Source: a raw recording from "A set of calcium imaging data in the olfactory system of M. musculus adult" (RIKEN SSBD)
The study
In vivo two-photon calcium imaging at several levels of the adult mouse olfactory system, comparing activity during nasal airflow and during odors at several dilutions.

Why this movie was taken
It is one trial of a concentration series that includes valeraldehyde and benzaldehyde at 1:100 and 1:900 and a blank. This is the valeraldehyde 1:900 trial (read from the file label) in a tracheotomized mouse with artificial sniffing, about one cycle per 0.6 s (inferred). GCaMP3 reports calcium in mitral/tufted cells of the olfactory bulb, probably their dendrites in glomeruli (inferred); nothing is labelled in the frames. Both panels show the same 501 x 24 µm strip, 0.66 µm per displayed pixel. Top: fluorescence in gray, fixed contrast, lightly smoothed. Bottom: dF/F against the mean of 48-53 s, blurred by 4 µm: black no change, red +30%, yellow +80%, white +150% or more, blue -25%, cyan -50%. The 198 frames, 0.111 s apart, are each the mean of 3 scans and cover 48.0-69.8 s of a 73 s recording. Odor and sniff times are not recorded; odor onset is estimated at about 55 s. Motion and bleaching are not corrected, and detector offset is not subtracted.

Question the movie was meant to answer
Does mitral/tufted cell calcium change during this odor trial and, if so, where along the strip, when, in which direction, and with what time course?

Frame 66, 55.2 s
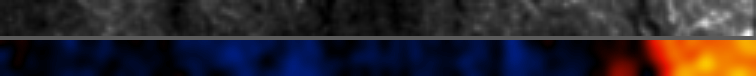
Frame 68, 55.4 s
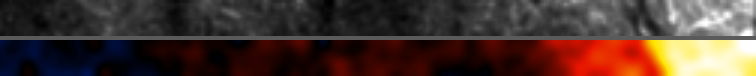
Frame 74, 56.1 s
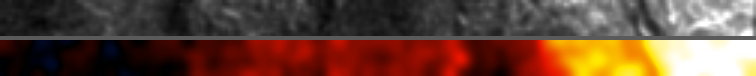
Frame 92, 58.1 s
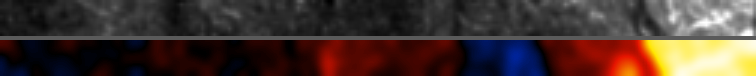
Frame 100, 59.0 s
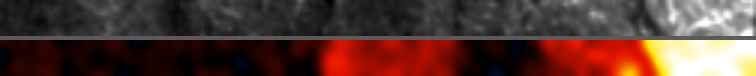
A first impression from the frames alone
Sniff pulses keep nearly the same size while the level beneath them collapses, suggesting a tonic plus a phasic component. The notes read the decline as each sniff adding less. Their own peaks and troughs suggest otherwise. Early pulses run from about +165% to +130%, then +155% to +115%, a swing of about 35-40 points. Late pulses run from about +60% to +29% and +50% to +19%, still about 30 points. The trough level falls roughly sixfold, from about +130% to about +20%. If identical brief bursts summed linearly with one fixed indicator decay, pulse size and trough level would shrink together and the peak-to-trough ratio would stay constant. It instead rises from about 1.3 to more than 2. Possible causes are a sustained odor drive that bridges the sniffs and later fades to leave a sniff-locked drive, slow calcium clearance at high load, or compression of early pulses by GCaMP3 nonlinearity.

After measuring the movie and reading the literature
Sniff pulses and their plateau fade separately
In one patch of one mouse's smell center, each sniff kept adding a calcium pulse only slightly smaller than before while the level beneath fell about sevenfold, whereas in one trial with a nine-fold stronger dose the level stayed high while the pulses shrank, so the two do not simply scale together.

What cannot be settled comes first. A separate steady drive and sniff bursts that merely last longer are not distinguishable in these data: variable-width bursts fit with lower error, and a tonic term wins only after penalising parameters. Sniffing was never paused, and airflow and indicator kinetics are not supplied.

What is seen is solid for one domain in one trial. This valeraldehyde-responsive patch follows every artificial sniff at 1.67 Hz. After 1:900 odor the trough above baseline falls about sevenfold (2.49 to 0.34) across 23 sniffs, while the rise at each sniff goes from 0.63, through 0.7-0.9, to 0.49. Peak-to-trough ratio climbs from 1.26 to 2.0-2.7. The darkest pixels and all three sub-regions agree, with negligible drift. Scan averaging damps early and late pulses alike.

The first reader's wording needs narrowing. Late pulses shrink by about a quarter and, after 62 s, track the level (slope 0.33). And the collapse is mostly a tail after a step near 61.5 s, probably odor offset, not adaptation during odor.

A single brief burst per sniff with fixed decay demands a constant ratio, and fails. The 1:100 trial tests the indicator. There, after about 62 s, the level holds at 1.6-1.7 while peak-to-peak falls from 0.47 to 0.26: not a repeat of the 1:900 pattern but the opposite fate. At matched level, 4 of 4 sniffs in the weak-odor tail and 5 of 5 during the strong odor fall further (0.63-0.92) than all 12 in the strong-odor tail (0.17-0.50). A static indicator nonlinearity alone cannot do that, nor can clearance set by calcium load alone. So activity bridging the sniffs, not proportional to the sniff-locked part, is well supported; its source is not.

Evidence against: in the strong-odor tail one of two other strongly sniff-locked domains also loses modulation (0.30 to 0.06-0.20) while the other keeps it, so weaker airflow is not fully excluded. Registration shifts about 2 px late in that trial. Early and late pulse maps in the weak trial correlate poorly (0.12). Fits leave structure. The blank is not response-free.

The source paper was not available. The principle is known: PMC8059884 reports tonic and inhalation-coupled glutamate signals in the same glomeruli, with coupling falling as concentration rises. New here is only the opposite post-odor fate of level and pulse at two doses in one domain, one trial each: worth repeating, with a sniff pause.

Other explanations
1. One brief fixed-width burst per sniff with fixed linear decay: predicts constant peak/trough; observed 1.26->2.7 and 1.1->2.0->1.1-1.2. Rejected (<5%).
2. Longer bursts per sniff at high drive instead of a separate tonic source: fits at least as closely, loses only on parameter count. Open, about 35%.
3. GCaMP3 compression or supralinearity alone: fails level-matched sniffs, 9 of 9 against 12 of 12. About 5% as sole cause; it may still compress the earliest pulses, so early on-odor constancy alone proves nothing.
4. Load-dependent clearance alone: fails peak-matched fall rates. About 5%; history-dependent buffering not excluded.
5. Changed artificial sniff strength late in Val100: rate is unchanged at 1.68 Hz. Of two other domains strongly sniff-locked before odor, one keeps its modulation (0.38 before, 0.54 late, with raised noise 0.11) and one loses part (0.30 before, 0.06 at 62.5-64.5 s, 0.20 late). Mixed evidence; about 10%. It would not explain Val900, where both keep theirs (0.33->0.32, 0.29->0.29).
6. Mixing of cells or neighbouring glomeruli, or a plane difference between trials: pulse/level ratio is fairly uniform (Val900 late 10-90%: 0.63-0.79) and images match at r=0.85. But the Val900 late pulse map correlates only 0.12 with the early one (the early one is affected by bright pixels near saturation), so cell-level mixing is not excluded.
7. Baseline below F0 in the tail: a constant ratio would need a baseline 1.19 F0 below F0 on the linearised scale, below display black (inference). Implausible.

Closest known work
Nearest: PMC8059884 (opened), glutamate imaging on mouse mitral/tufted dendrites with some calcium. Reports inhalation-linked transients and an explicit 'tonic component'; the same glomerulus coupled to respiration for one odorant and not another; higher concentration adding tonic signal in some glomeruli and lowering coherence with 2-Hz inhalation (0.86->0.56); prolonged increases after odor offset. Same: separable tonic and sniff-coupled signals, stronger odor with less sniff modulation. Left as new: the per-sniff pulse-against-level analysis and the opposite post-odor fate at two doses in one domain.
PMC6597857 (opened): excitation often outlasting a 4-s inter-sniff interval, proposed to set tonic excitability; no pulse/level dissociation in the passages read.
PMC7378796 (opened): sniff-locking in GCaMP6f with indicator delay; no tonic/phasic separation in the passages read.
PMC3610170 (opened): respiration-linked GCaMP2 signals, also without odor; not this measurement in the passages read.
PMC3761593 (odor afterimage): not available.

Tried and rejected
Saturation, drift and sharpness as cause in Val900: rejected. Off-frequency control: pulses real. Six static nonlinearities with fixed bursts, without tonic drive: all worse. Overlapping-window p values from a check: dropped in favour of non-overlapping sniff counts. Variable-width bursts: not rejected. Deconvolution with tau 0.2 and 0.3 s: between-sniff minimum falls from 1.3-1.9 to 0-0.2 in Val900 but stays 1.2-1.3 late in Val100; depends on the assumed tau. Other odors as replicates: too weak here. Absolute sniff phase: not interpreted because of frequency mismatch.

